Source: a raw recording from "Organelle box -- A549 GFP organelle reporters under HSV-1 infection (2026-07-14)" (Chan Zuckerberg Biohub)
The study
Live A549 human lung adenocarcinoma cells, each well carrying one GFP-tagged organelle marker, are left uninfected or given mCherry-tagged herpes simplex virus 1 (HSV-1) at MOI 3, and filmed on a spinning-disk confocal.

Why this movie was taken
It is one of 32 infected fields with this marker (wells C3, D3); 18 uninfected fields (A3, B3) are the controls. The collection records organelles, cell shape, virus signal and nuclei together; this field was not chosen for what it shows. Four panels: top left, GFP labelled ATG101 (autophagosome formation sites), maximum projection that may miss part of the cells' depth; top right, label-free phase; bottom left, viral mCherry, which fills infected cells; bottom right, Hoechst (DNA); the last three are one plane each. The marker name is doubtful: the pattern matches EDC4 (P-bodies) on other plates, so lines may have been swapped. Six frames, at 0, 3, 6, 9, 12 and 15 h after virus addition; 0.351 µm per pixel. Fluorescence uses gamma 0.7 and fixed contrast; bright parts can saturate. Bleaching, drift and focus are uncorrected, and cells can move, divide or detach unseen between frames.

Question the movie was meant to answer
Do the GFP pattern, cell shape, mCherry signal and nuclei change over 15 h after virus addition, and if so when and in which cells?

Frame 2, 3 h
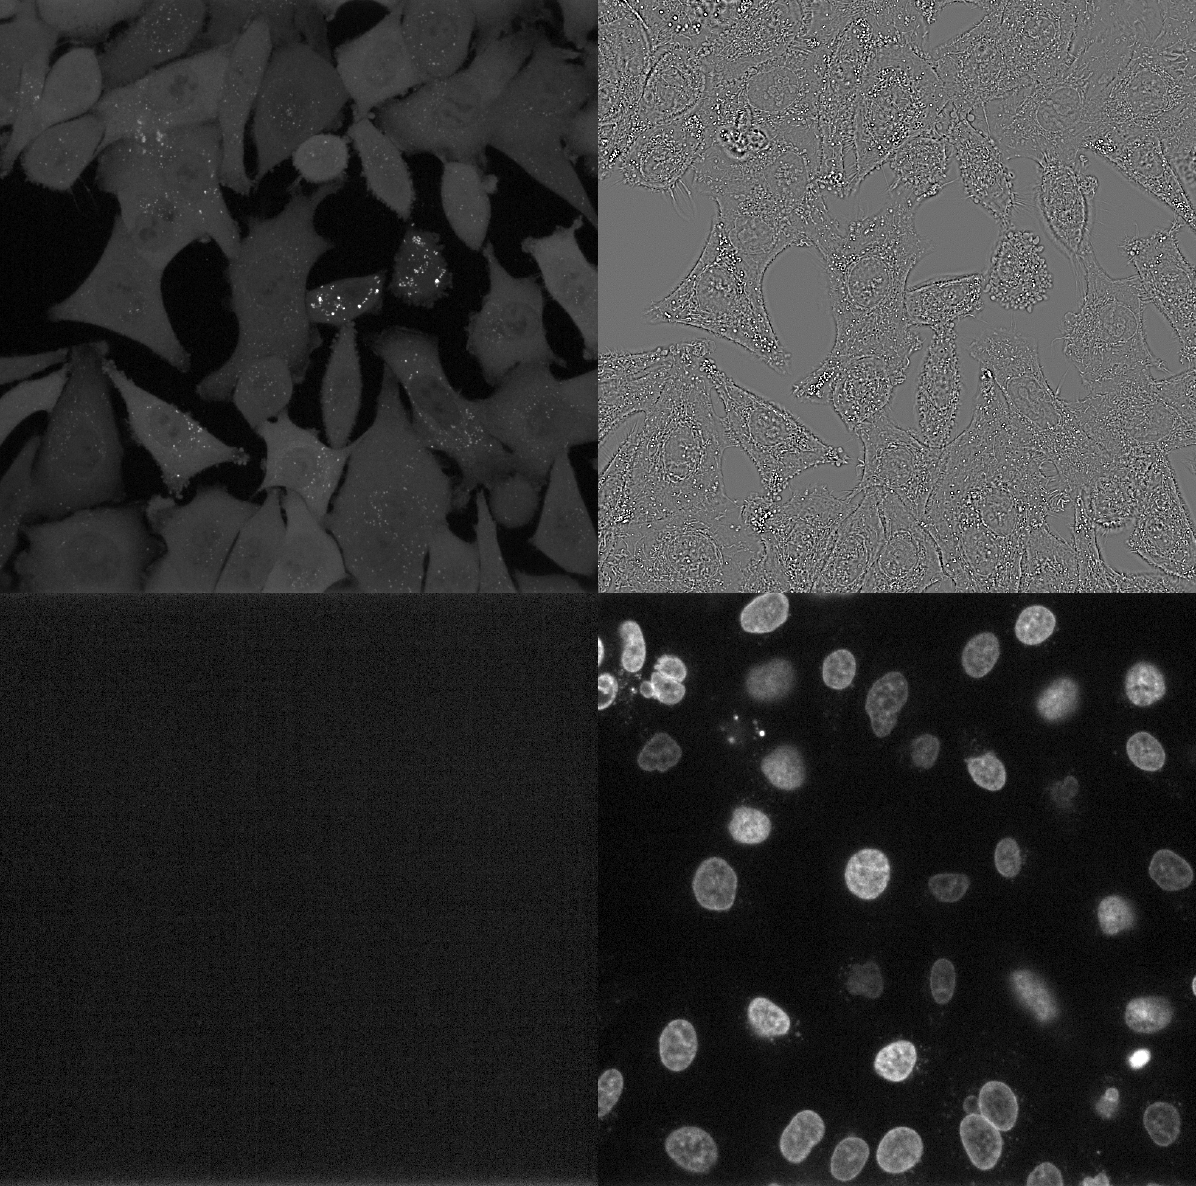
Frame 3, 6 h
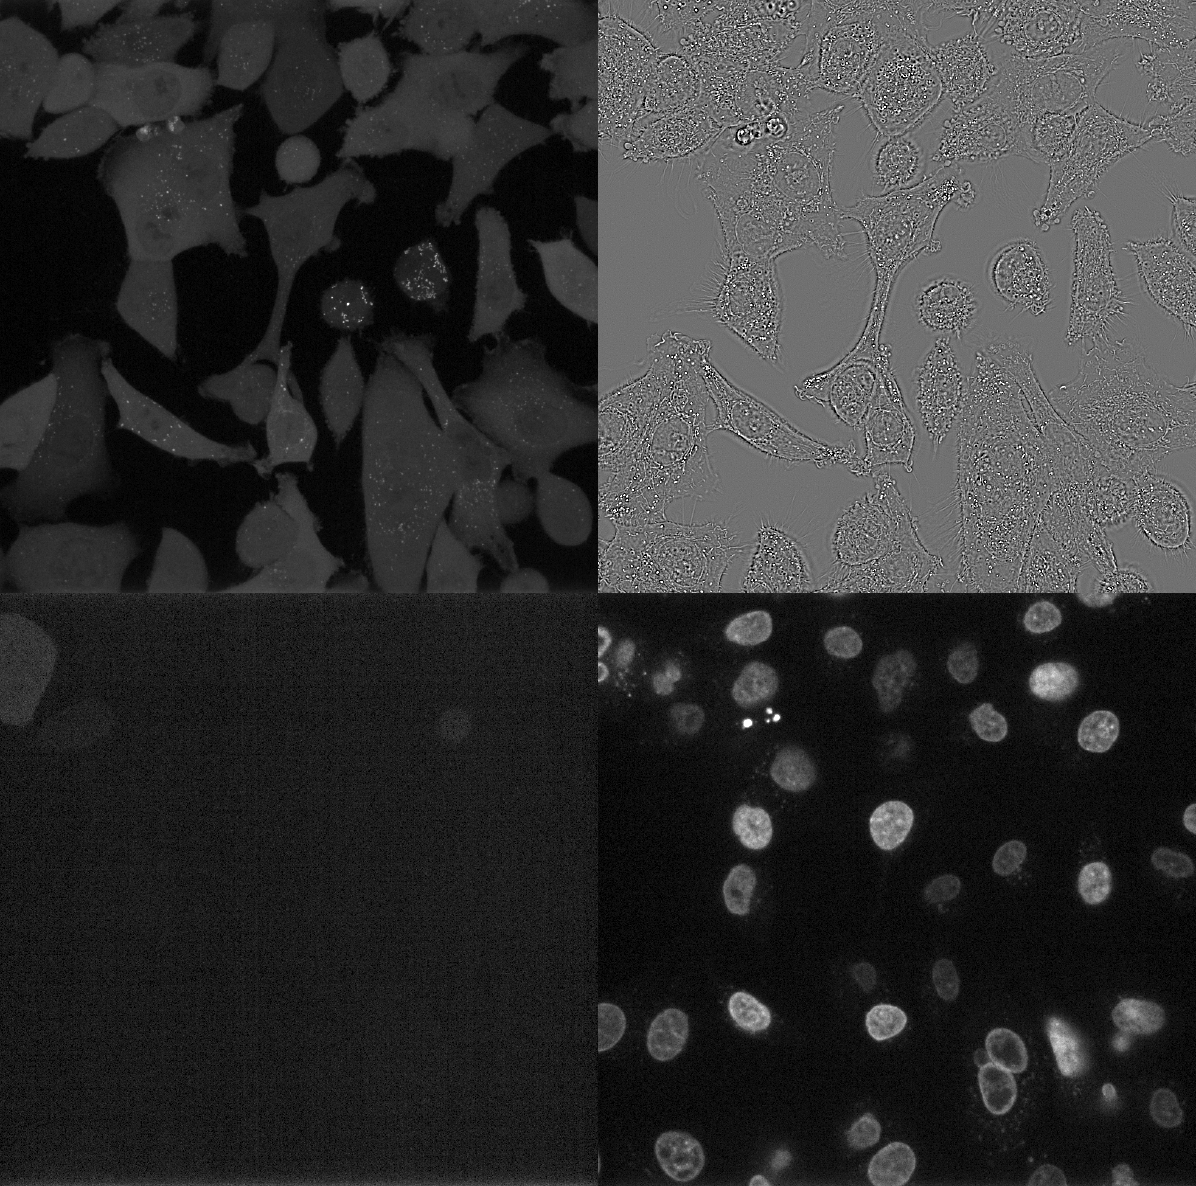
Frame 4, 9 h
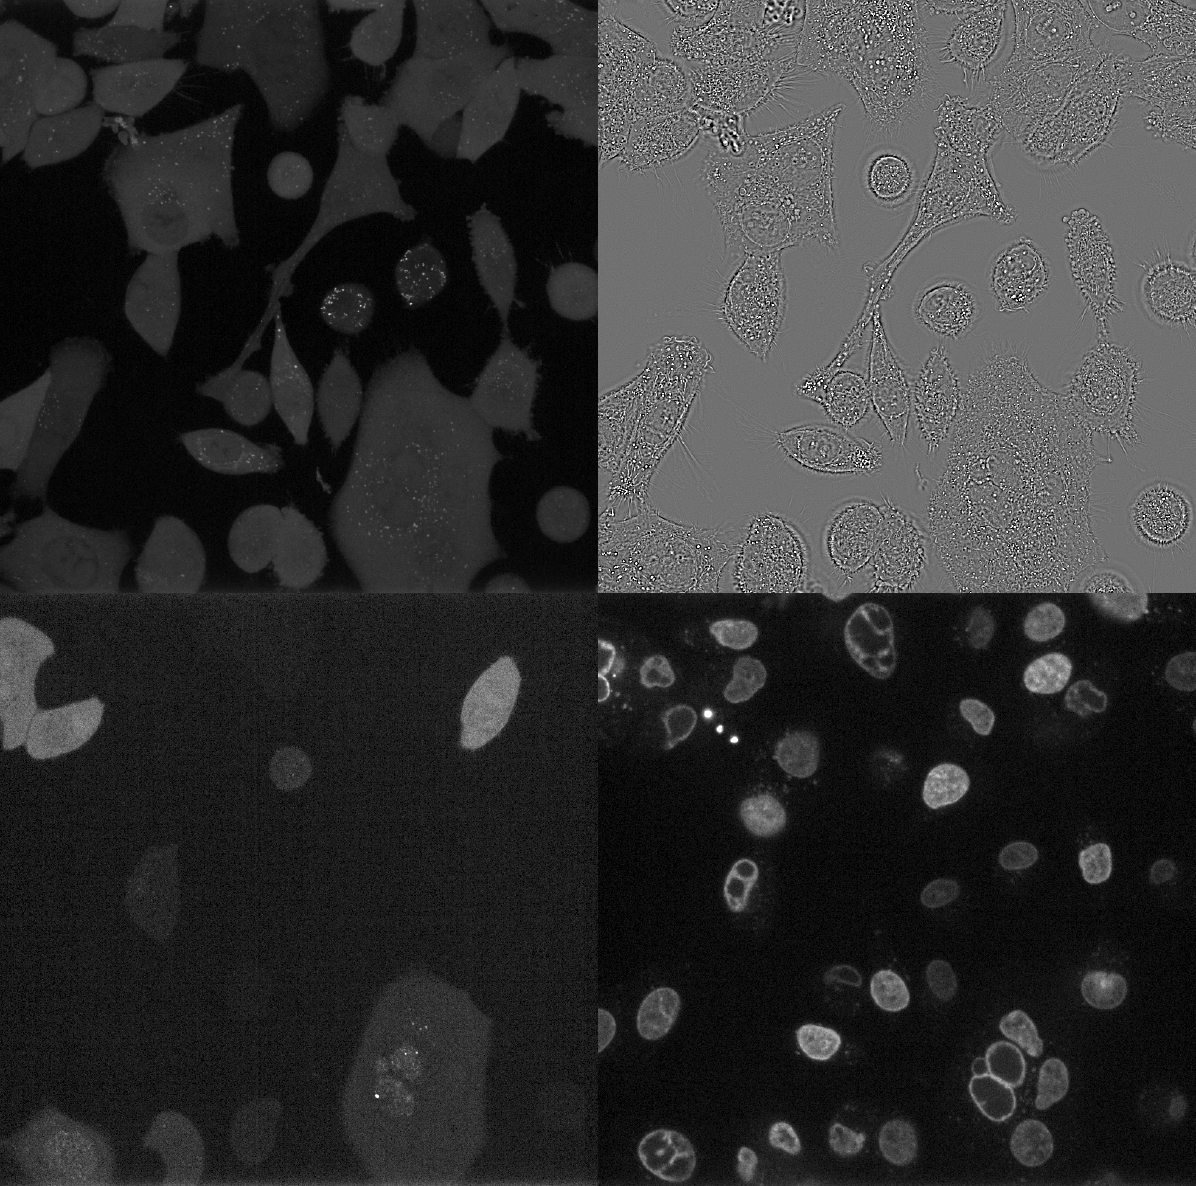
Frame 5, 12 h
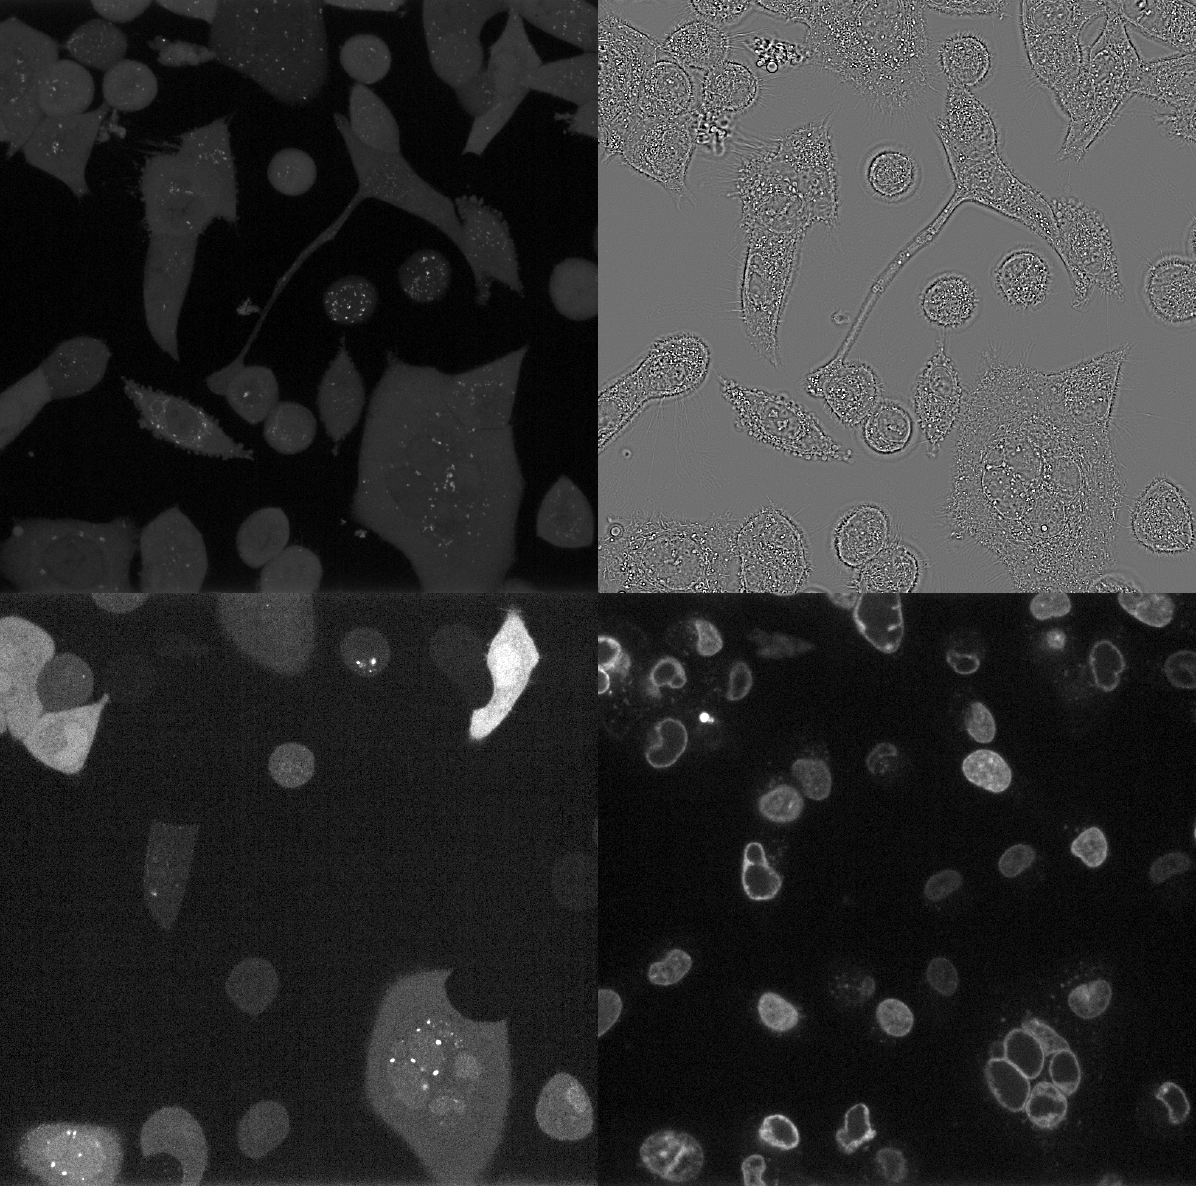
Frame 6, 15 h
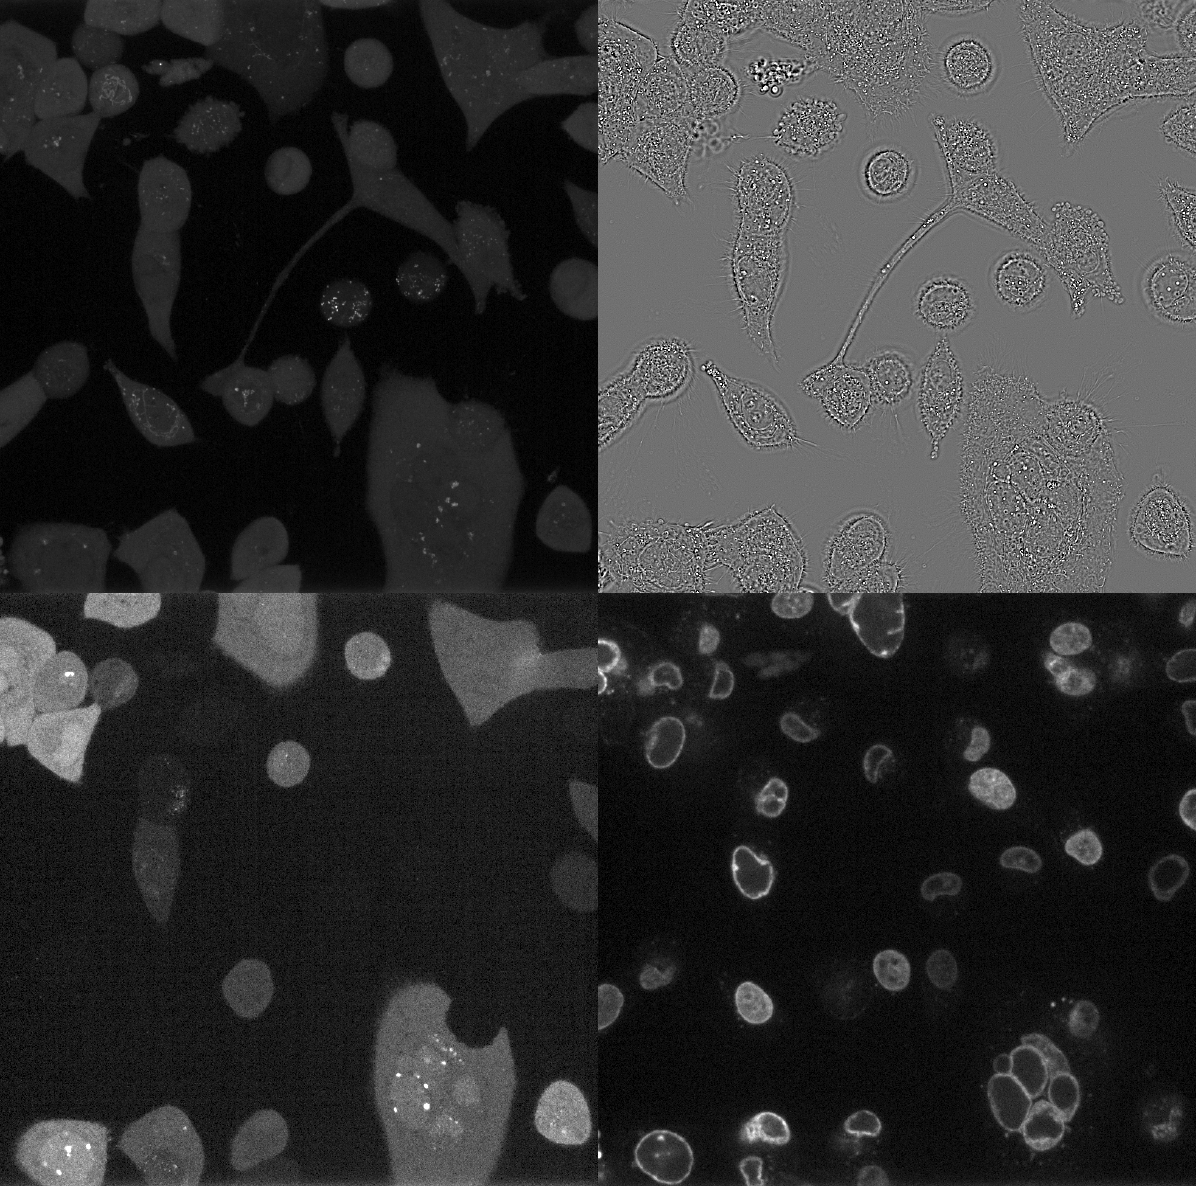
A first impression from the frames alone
Nuclei sharing one infected cytoplasm are taken over at different times. Seen: the two original nuclei are both hollow by 9 h. Three textured nuclei then lie within the same mCherry outline. By 12 h one of them is hollow, one has a cleared centre and one stays textured, and all are packed around the original pair. Established: HSV-1 replication compartments marginate host chromatin, and viral glycoproteins can fuse cells. Inference: the original sister nuclei changed together, while the late joiners lagged and differed from one another. Replication capacity therefore seems to be set partly nucleus by nucleus, perhaps by genome arrival, and shared cytoplasmic viral protein does not simply equalise it. The recruited nuclei could instead have been infected independently before fusion.

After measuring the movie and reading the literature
Nuclei in one fused infected cell change separately
In three herpes-infected lung cells that appear to have fused with neighbours, all five nuclei brought in were still textured when first seen beside an emptier nucleus, and two of the five emptied later in the film; why they lagged is not known.

What is missing comes first: there is no membrane label, genome label or ICP4/ICP8 stain, and frames are 3 h apart. Fusion is inferred and the cause of the lag is untested.

A cell with two large nuclei near the lower edge seems to absorb neighbours. Its nuclei are textured at 3 h, already emptying at 6 h before mCherry is visible in it, and hollow at 9 h (core/rim DNA 0.19, 0.23). They were not perfectly matched at 6 h (0.25, 0.48). Neighbours look separate in GFP at 6 h, although one of two line profiles shows only a slow fall. At 9 h GFP and mCherry run on to three more nuclei, while an unfused neighbour keeps a sharp mCherry edge (25 to 11). GFP alone missed that edge at 12 h, so the single mCherry plane carries the argument.

The three recruits are textured at 9 h (0.69-0.81). Two are hollow at 12 h (0.21, 0.22), though one keeps a thick rim; the top one stays textured to 15 h and is the least certain. Two of three other infected fields show one similar cell each, with one recruit each. In total 5 of 5 recruits in 3 cells were textured when first seen, and 2 of 5 became hollow. In one of these cells both nuclei were textured before fusion, so the order there was set during or after it. A fourth possible fusion was uninformative. Two uninfected fields showed no obvious fusion or hollowing.

Is the lag special? At 9 h, 12 of 16 nuclei in comparably mCherry-positive surroundings were hollow and 3 textured, so textured recruits are unusual for their cytoplasm. But 13 of 24 nearest neighbours of hollow nuclei were textured, and three textured neighbours would be ordinary (0.28 at the overall rate). mCherry may simply have flowed in. Recruits did not hollow significantly faster than unfused nuclei (2/3 against 3/14, p=0.19).

So the observation holds and the interpretation is only partly supported. In these 3 cells sharing a cytoplasm did not equalise nuclei within a frame. Whether each nucleus needs its own genome, or was already infected on its own schedule, cannot be told apart; the second needs nothing new, since onset varies widely between cells (PMC6570482). Hollowing as a sign of a large replication compartment is established (PMC5473834), and HSV-1 syncytia are known (PMC5962101).

The record has no paper and does not mention this. What may be new is the time course of differently staged nuclei within an apparent HSV-1 syncytium, within a limited search. I rate it a modest case of a known kind.

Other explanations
(a) Independent infection of neighbours before fusion, about 50% as cause of the lag. For: MOI 3; unfused nuclei equally staggered (14/58 tracked textured nuclei hollowed from 9 to 12 h); neighbours of hollow nuclei often textured (13/24). Against: nothing decisive; joiners were mCherry-negative at 6 h, but so was the original cell. (b) Infection by the first cell's genomes after fusion, about 30%. For: textured at 9 h, 2/3 hollow at 12 h. Against: not significantly faster than unfused nuclei (3/14, p=0.19; 14/58, p=0.17), and 3 of all 5 recruits never became hollow. (c) Nucleus-intrinsic differences such as cell cycle, about 15%; untested. (d) Overlapping separate cells, about 10%. Against: continuous GFP and mCherry profiles and clustering of nuclei. For: GFP is a projection and showed no clear gap at the unfused 12 h edge, so the mCherry plane carries the argument, and two overlapped cells could match in mCherry by chance. (e) Focus, about 5% for the main contrast: sharp textured and hollow nuclei lie in one plane; more serious for the top joiner and the field_D_3_7 joiner at 12 h. (d) and (e) concern whether it is real; they do not add to a-c.

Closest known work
Nearest opened: PMC6570482, live HSV-1 ICP4-YFP imaging in fibroblasts; individual cells differ greatly in onset and rate. Same: asynchrony under one inoculum. Differs: cells, not nuclei in one cytoplasm. PMC5962101 (opened): HSV-1 syncytia counted as three or more nuclei; says fusion rarely occurs in HSV-1 infections; syncytial mutations in gB, gK, UL20, UL24. Differs: fixed endpoints; passages read do not stage nuclei. PMC5473834 (opened): chromatin pushed to the rim by the enlarging replication compartment, the readout used here; no staggering in passages read. PMC9431706 (opened): average 2.0 genomes start expression per lytic cell; relevant to genome-limited nuclei. PMC13556964 (opened): review of syncytium-forming HSV-1; no match for 'asynchron'. PMC8537622 and PMC10892784: abstracts only. Left as new: a time course of nuclei at different stages inside an apparent HSV-1 syncytium, 5 nuclei in 3 cells.

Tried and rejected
Watershed of the packed nuclei misassigned nuclei at 12 and 15 h, and some a check discs were off-centre; a check replaces their Hoechst ratios. The bright/dim pair in field_D_3_7 looked fused only through display saturation; rejected. Faster hollowing of joiners: not significant. Neighbour-of-hollow null: three textured neighbours at 9 h are not unusual. mCherry-matched null: textured nuclei are a minority (3/16) in unfused-region mCherry-positive surroundings at 9 h, but the ring around a nucleus can include another cell and the repeat cells in other movies were not removed. mCherry cannot date infection, because the originals cleared before it was visible. Ten searches (titles and abstracts) found no such description; older polykaryocyte work may be missed. Raw-data effects: the GFP projection could hide an overlap, and a single Hoechst plane could make a nucleus look more or less hollow; gamma was undone before measuring and excerpting cannot create the contrast between nuclei within one frame.

